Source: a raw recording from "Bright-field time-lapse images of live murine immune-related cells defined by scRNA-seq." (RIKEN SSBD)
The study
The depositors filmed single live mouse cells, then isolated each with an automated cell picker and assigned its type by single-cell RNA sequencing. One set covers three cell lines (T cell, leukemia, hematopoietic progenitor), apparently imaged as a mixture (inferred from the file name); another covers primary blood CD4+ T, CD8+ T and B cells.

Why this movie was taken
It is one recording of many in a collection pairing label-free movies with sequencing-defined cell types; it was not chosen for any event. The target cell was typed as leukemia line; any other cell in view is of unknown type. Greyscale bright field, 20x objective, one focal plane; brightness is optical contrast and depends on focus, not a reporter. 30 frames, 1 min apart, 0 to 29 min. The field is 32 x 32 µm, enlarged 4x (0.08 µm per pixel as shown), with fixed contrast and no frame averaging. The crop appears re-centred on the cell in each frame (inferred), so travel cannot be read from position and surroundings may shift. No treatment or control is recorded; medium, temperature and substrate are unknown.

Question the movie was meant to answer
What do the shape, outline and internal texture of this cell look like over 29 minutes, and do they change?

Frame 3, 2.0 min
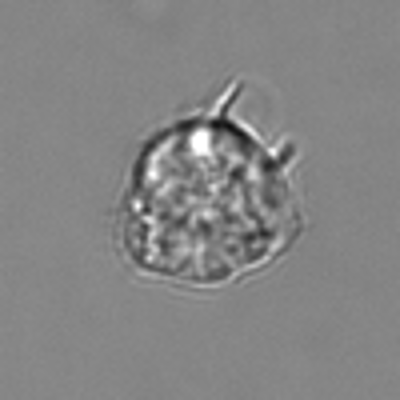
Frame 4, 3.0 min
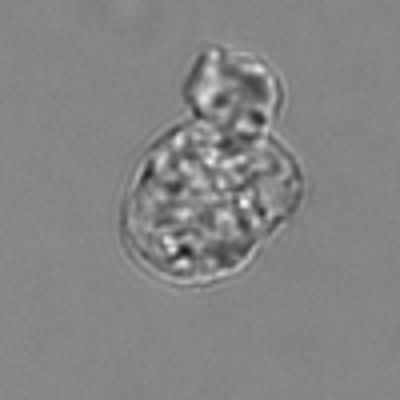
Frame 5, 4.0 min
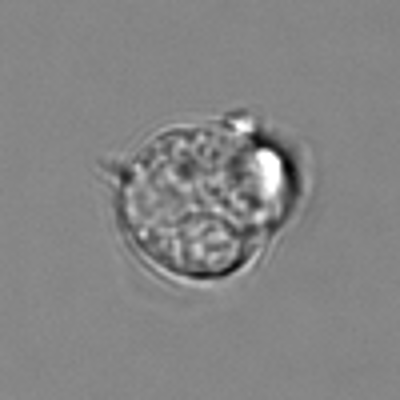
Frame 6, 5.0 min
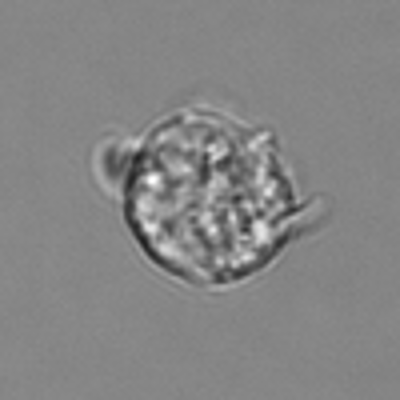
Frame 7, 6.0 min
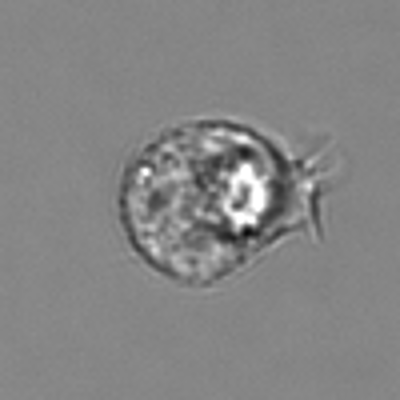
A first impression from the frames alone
Faint sheets come before larger lobes or flaps at the same site. Seen: the spike-and-arc pattern at 2 min is followed by the large lobe at 3 min. The one at 10 min is followed by a crumpled lobe at 11 min, the one at 22 min by a veil and folds at 23 min, and the one at 27 min by a broad clear flap at 28 min. The larger 24 min flap instead disappears, leaving a dark streak inside the margin. Inference: a thin sheet, probably actin-supported, may be the first stage of most large protrusions, which then fold, fill with cytoplasm or fall back. Bleb-first growth would not predict a straight-edged veil beforehand.

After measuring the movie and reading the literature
Thin veils sometimes precede lobes on leukemia cell
On one mouse leukemia cell, 15 of 29 faint veils had a thicker lobe near the same place a minute later, against about 9 expected by chance, but the excess depends on detection settings, most new lobes had no veil first, and one-minute frames cannot show that a veil turns into a lobe.

What cannot be shown comes first. Frames are a minute apart, in one focal plane, with no label and no blind scoring, so no veil can be followed into a lobe, and no other cell shows the claimed order (0 of 5).

What is seen: one leukemia cell whose surface changes completely between frames. Faint curved outlines beyond the margin at 2, 10, 22 and 27 min are real. Those at 2 and 27 min are bordered by spikes.

Of four named pairs, 2 to 3 min matches within 20 degrees, 10 to 11 min within 38, and 27 to 28 min is weak because the cell has elongated out of the crop. The 22 to 23 min pair fails: the next veil is 71 degrees away and the lower-left fold was already there. Across the film, 15 of 29 veils had a dense lobe within 45 degrees a minute later, about nine by chance. Corrected for the ten settings tried, p is 0.037, or 0.079 without the last three frames. The excess vanishes at the strictest lobe threshold. Lobes followed by veils were at chance (3 of 31), not significantly below it. New lobes had a prior veil in 10 of 23 cases against six by chance, which is not most.

Elsewhere, a polarised leukemia cell has veils and protrusions side by side at every lag; two more leukemia cells have too few events or no excess; the progenitor and T cell lack pairs. The progenitor gives 13 false halo veils, so some main-cell veils may be optical.

Could processing produce this? The veils are not made by enlargement or contrast, but re-centring, cell rotation and the single focal plane add angular error, defocus can turn one structure from faint to dense, and the 32 um crop cuts the last frames. One-minute sampling can make separate events look like a sequence.

The best reading is ordinary ruffling by sheets that fold or collapse (about 60%). The nearest opened paper shows this in HL-60 cells: sheets grow from ridges at about 12 um per minute, combine into rosettes, need Arp2/3 and collapse into filopodia-like tangles. Spike-supported veils are known as tent pole ruffles. At that speed a few-micrometre protrusion takes under a minute (inference), so a lobe may be a new event. Actin content is untested. The argument against blebs fails, because the arcs are not straight. The record is silent and no paper was found. What is left as new is a weak site excess in one cell.

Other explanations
1. Independent protrusions at shared active flanks. For: 22->23 min fails; no excess at dense threshold 18; plate16_7 shows coincidence at every lag; linear ruffles can form within 1 min (PMC11507850), so the lobe may be a new event. Against: in the main cell lobe-then-veil at one minute is at chance (3/31 against 4.2), and lobe-to-lobe persistence is near chance (9/31 against 8.3). About 25%.
2. Out-of-focus smooth blebs. For: arcs at 2 and 10 min are convex with little texture, contrast depends on focus, and the straight edge used to exclude blebs is not seen. Against: spikes border arcs at 2 and 27 min; lobes are crumpled. About 10%.
3. Optical halo or cell tilt. For: the detector calls halo crescents veils (13 on the round progenitor cell, 0 lobes). Some of the 29 veils may be halo. Against: the four named ones protrude locally beyond the rim. About 5%.

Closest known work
Nearest: PMC5614560 (opened at passages), HL-60 leukemia-derived neutrophil-like cells. Free-standing thin sheets project into medium, start as linear ridges growing about 11.9 um/min, converge or spawn sheets to make rosettes, need Arp2/3, and about 75% collapse into filopodia-like tangles. Same: thin sheet, complex folded protrusion, collapse. Differs: human migrating cells, labelled lattice light sheet, and spikes mostly mark collapse rather than onset. Left as new: only a weak site-and-order excess in one label-free mouse leukemia cell.
PMC8355319 (opened at passages): discusses reported tentpoles supporting membrane veils in LPS-treated RAW 264.7 macrophages; finds about 88% of macropinosomes form by ruffle collision.
PMC8375126 (opened at passages): tent pole ruffles, filopodia that appear to raise the ruffle, also on cancer cells; continuity with wave-like ruffles.
PMC11507850 (opened at passages): review of spike-like and veil-like parts of linear ruffles, formed within 1 min.
PMC8042924: not opened; abstract only, Rac1-induced lamellar ruffles.

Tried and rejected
Whole-profile angular peaks were dominated by halo crescents and replaced by component detection (then 22). Five threshold pairs and two tolerances were tried and all are reported, with a correction across them: best z 2.74, familywise p 0.037 (30 frames); 2.48, p 0.079 (27 frames); p of the mean z 0.010 and 0.018. A time-shifted null gave p from 0.00 to 0.05 at four threshold pairs but 0.27-0.41 at dense threshold 18. All lobes looked at backwards: 12/33 with a veil one frame before, 8.1 by chance, p 0.0525. Veil-to-veil persistence 9/29 against 6.6 and lobe-to-lobe 9/31 against 8.3, so simple persistence is weak. Veils and lobes also coincide in the same frame (0.33-0.40). Detection was not blind. The gain=2 view saturated and was not used.

